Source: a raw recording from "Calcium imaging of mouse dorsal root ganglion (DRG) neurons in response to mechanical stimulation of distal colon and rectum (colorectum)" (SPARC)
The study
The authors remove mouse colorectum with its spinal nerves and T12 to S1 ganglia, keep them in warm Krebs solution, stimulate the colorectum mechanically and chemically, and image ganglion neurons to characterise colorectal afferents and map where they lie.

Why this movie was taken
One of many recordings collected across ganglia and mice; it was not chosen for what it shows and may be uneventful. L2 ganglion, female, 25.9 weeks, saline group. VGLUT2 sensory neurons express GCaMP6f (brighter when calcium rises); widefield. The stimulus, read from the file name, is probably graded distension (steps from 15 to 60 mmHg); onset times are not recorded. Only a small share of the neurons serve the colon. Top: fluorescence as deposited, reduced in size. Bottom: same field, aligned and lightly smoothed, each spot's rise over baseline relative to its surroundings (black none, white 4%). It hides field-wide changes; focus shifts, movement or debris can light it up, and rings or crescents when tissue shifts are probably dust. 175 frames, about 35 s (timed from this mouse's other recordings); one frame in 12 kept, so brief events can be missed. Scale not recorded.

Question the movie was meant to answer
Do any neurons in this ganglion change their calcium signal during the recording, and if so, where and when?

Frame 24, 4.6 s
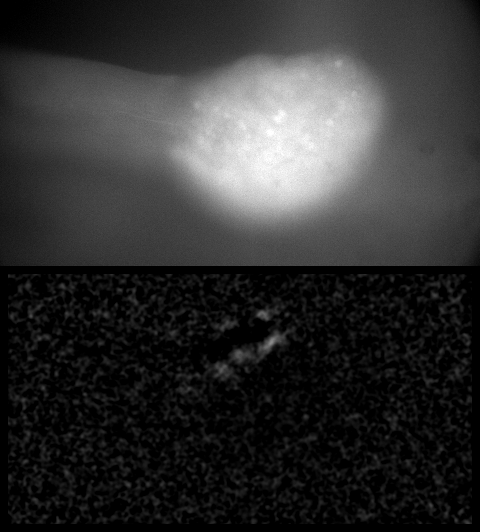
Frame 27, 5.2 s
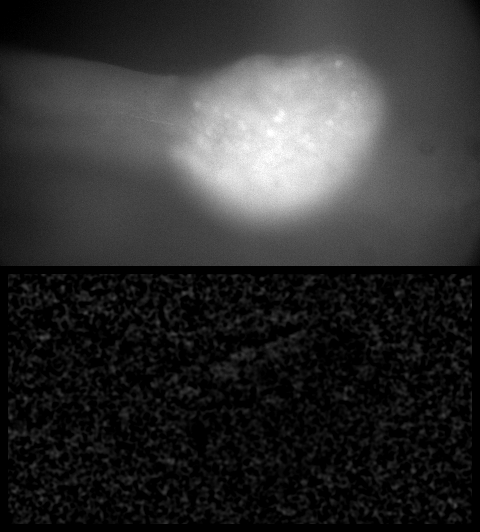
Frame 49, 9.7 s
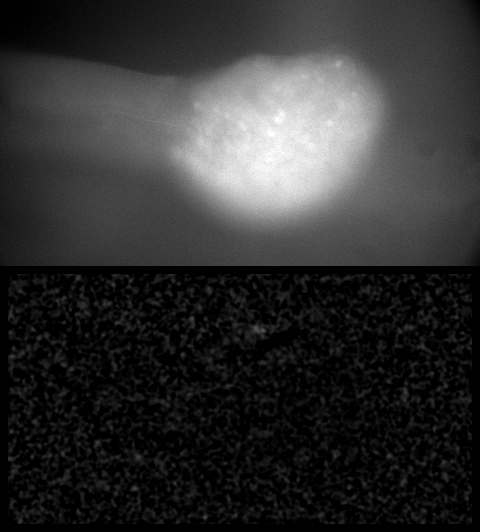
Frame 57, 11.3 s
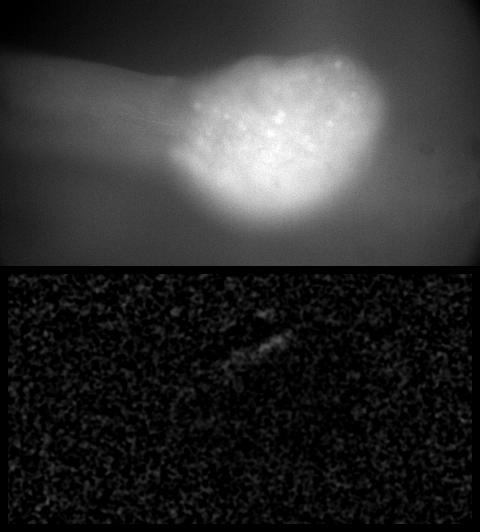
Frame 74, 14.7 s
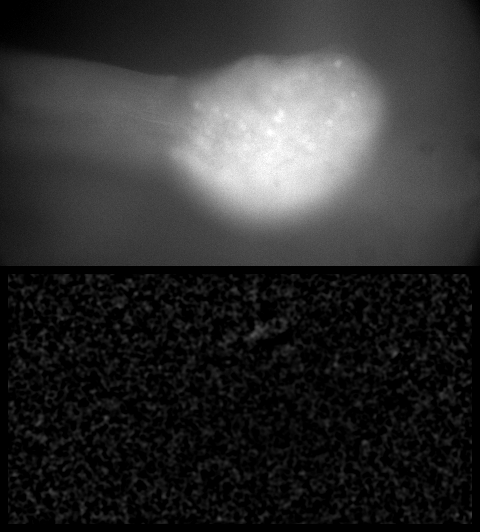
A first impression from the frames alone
One neuron probably fires twice, about 4.5 s apart, then stays silent. Seen: a compact spot appears at 5.4 to 6.0 s (about 1.5%) and again in the same place at 9.9 to 10.7 s (about 2.5%), while the ganglion holds nearly still. It is absent after larger whole-ganglion jumps (13.6, 29.4 to 29.8 s). Known: spikes invading a DRG soma admit calcium and brighten GCaMP6f. Inference: this is the best candidate for a real calcium response in the movie. The second event is larger, which could mean more spikes at a higher pressure step, or simply variable spontaneous firing. The map is lightly smoothed, so the true events may be taller and shorter than shown. L2 is not a main colorectal level, so a link to the colon is a guess.

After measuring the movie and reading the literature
One sensory neuron blinks twice, cause unsettled
One spot the size of a nerve cell in a spinal sensory ganglion really does light up briefly twice, most likely because the cell fired, but whether stretching the colon caused it cannot be told from one recording.

One sensory neuron in this L2 ganglion probably fired twice; why is unsettled. The count is one spot, two flashes, one movie. Valve times, full-rate frames and a repeat of this cell are all missing.

What is seen is firm. In the raw panel a round spot about five pixels wide, away from the nerve, brightens by about 2% at 5.4 s and 2.8% at 10.1 s, each for about 0.8 s. In the ganglion interior, these are the two largest positive transients in per cent, in one place, and the largest sign-flipped control is 1.5%. They survive four choices of measuring disk. Simulated shift or blur changes the spot by at most 0.3%, and neither alignment nor smoothing was needed to see it.

Some measurements are less kind. Scaled by local noise, the first flash is only joint third and sign-flipped peaks exceed it. A different filter ranked neither flash as exceptional. At the second flash other interior points also rise, by about 1%, so movement contributes a little then. Decay times are too uncertain to identify the indicator. The recurrence at one soma-sized place is what makes calcium entry the best reading, at about 88%.

The cause was not tested directly. Tissue jolts hint at a clock: a rhythm of 24 frames on and 8 off appears in this mouse's second recording and in a documented distension movie, matching the paper's four 5-second steps. In the main movie extra jolts blur it. On that clock the flashes follow the start and the release of the gentlest step. The first reader's higher-pressure explanation does not fit this, and the size difference between flashes is about one noise unit.

But the match is weak. Sliding the pair along the recording matches the clock in 8 of 153 positions, and matches this movie's own jolts in 29 of 153. No clear flash follows the six later edges, and the second recording shows none at this place, though its focus may differ. Spontaneous firing is therefore at least as likely as a response to distension; traction on the nerve is less likely because larger jolts evoke nothing.

Brief transients in single ganglion neurons, including L2, are what the source paper describes (PMC7991386), although its 3% detection rule might miss this one. Rapidly adapting splanchnic endings are known too, with higher thresholds (PMC6288476). What remains new is only a possibility: a cell marking the beginning and end of a gentle stretch. Pressure logs and repeats at the same focus would decide.

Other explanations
1. Spontaneous or preparation-driven firing, timing by chance. About 45%. For: two events only, nothing clear at six later edges, no repeat in Lyr2, chance match 5-19%. Against: both events do follow a movement edge.

2. Response to start and release of the lowest distension step. About 30%. For: timing on the inferred clock. Against: everything listed under 1; larger later steps evoke nothing.

3. Traction on nerve or ganglion exciting the axon or soma. About 13%. For: follows movement. Against: larger jolts at frames 81, 89, 122, 147-149 give nothing.

4. Movement, focus or alignment artefact. About 8%. For: other, smaller positive peaks at frame 50. Against: simulated shift and blur are far too small, fades while displacement persists, no dipole, no other pixel pairs at frames 25/49 above 0.75 %. Real out-of-plane motion was imitated only by blurring, so it is not fully excluded.

5. Debris or noise. About 4%. Against: several frames, several pixels, same place 4.4 s later.

6. Higher pressure recruiting more spikes (first reader). Not supported: event 2 falls at the inferred end of step 1, and the size difference is about 1 sd.

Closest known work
Nearest, PMC7991386 (opened): same lab, preparation, stimulus and indicator; distension-evoked GCaMP6f transients in single DRG neurons including L2. A brief transient in one DRG neuron is therefore ordinary. Left as new: only that this cell's two flashes may bracket the lowest step, which is untested.

PMC6513768 (opened): GCaMP6f transients matched to single action potentials by intracellular recording, usually >3%, back to baseline in 1-2 s; few spikes at threshold. Differs: L5-S1, pelvic nerve.

PMC6288476 (opened in part, review): splanchnic mesenteric afferents often adapt rapidly to distension. Differs: noxious thresholds, whereas this cell would respond at the lowest step only.

PMC4226564 and PMC10105732: search results only, not opened.

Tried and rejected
- My earlier 3% chance estimate treated the two events as independent; given their spacing it is 5-8%, or 19% using the movie's own jolts. The timing claim was lowered.
- Could processing make it? The aligned, smoothed panel cannot be the cause, since the spot is in the upper panel without alignment or temporal smoothing and with four disk sizes. That panel was reduced in size, which dilutes but would not create a recurring spot; keeping one frame in 12 hides the true peak, onset and any short events. Inference.
- Sub-pixel shift or defocus: simulated, too small.
- First matched filter: Z 4.0 and 4.8 only, dominated by the moving notch.
- Lyr1 and Lyr2 as simultaneous planes: motion differs in detail, so treated as separate runs. Inference.
- Same cell in Lyr2: best nearby 3-frame mean 1.23 % at frame 84, noise level.
- Third response at frame 124: 0.76 %; step-4 pair 3.6 px away is 0.75 against 0.73 elsewhere. Not claimed.
- Paired cells elsewhere: positive and sign-flipped values similar. In T12 and L1 files controls reach 2.2-2.5 %, in T13 1.3 %, so a small blink could be missed.
- Step-like spots in the T13 file coincide with a 2-3 px shift.

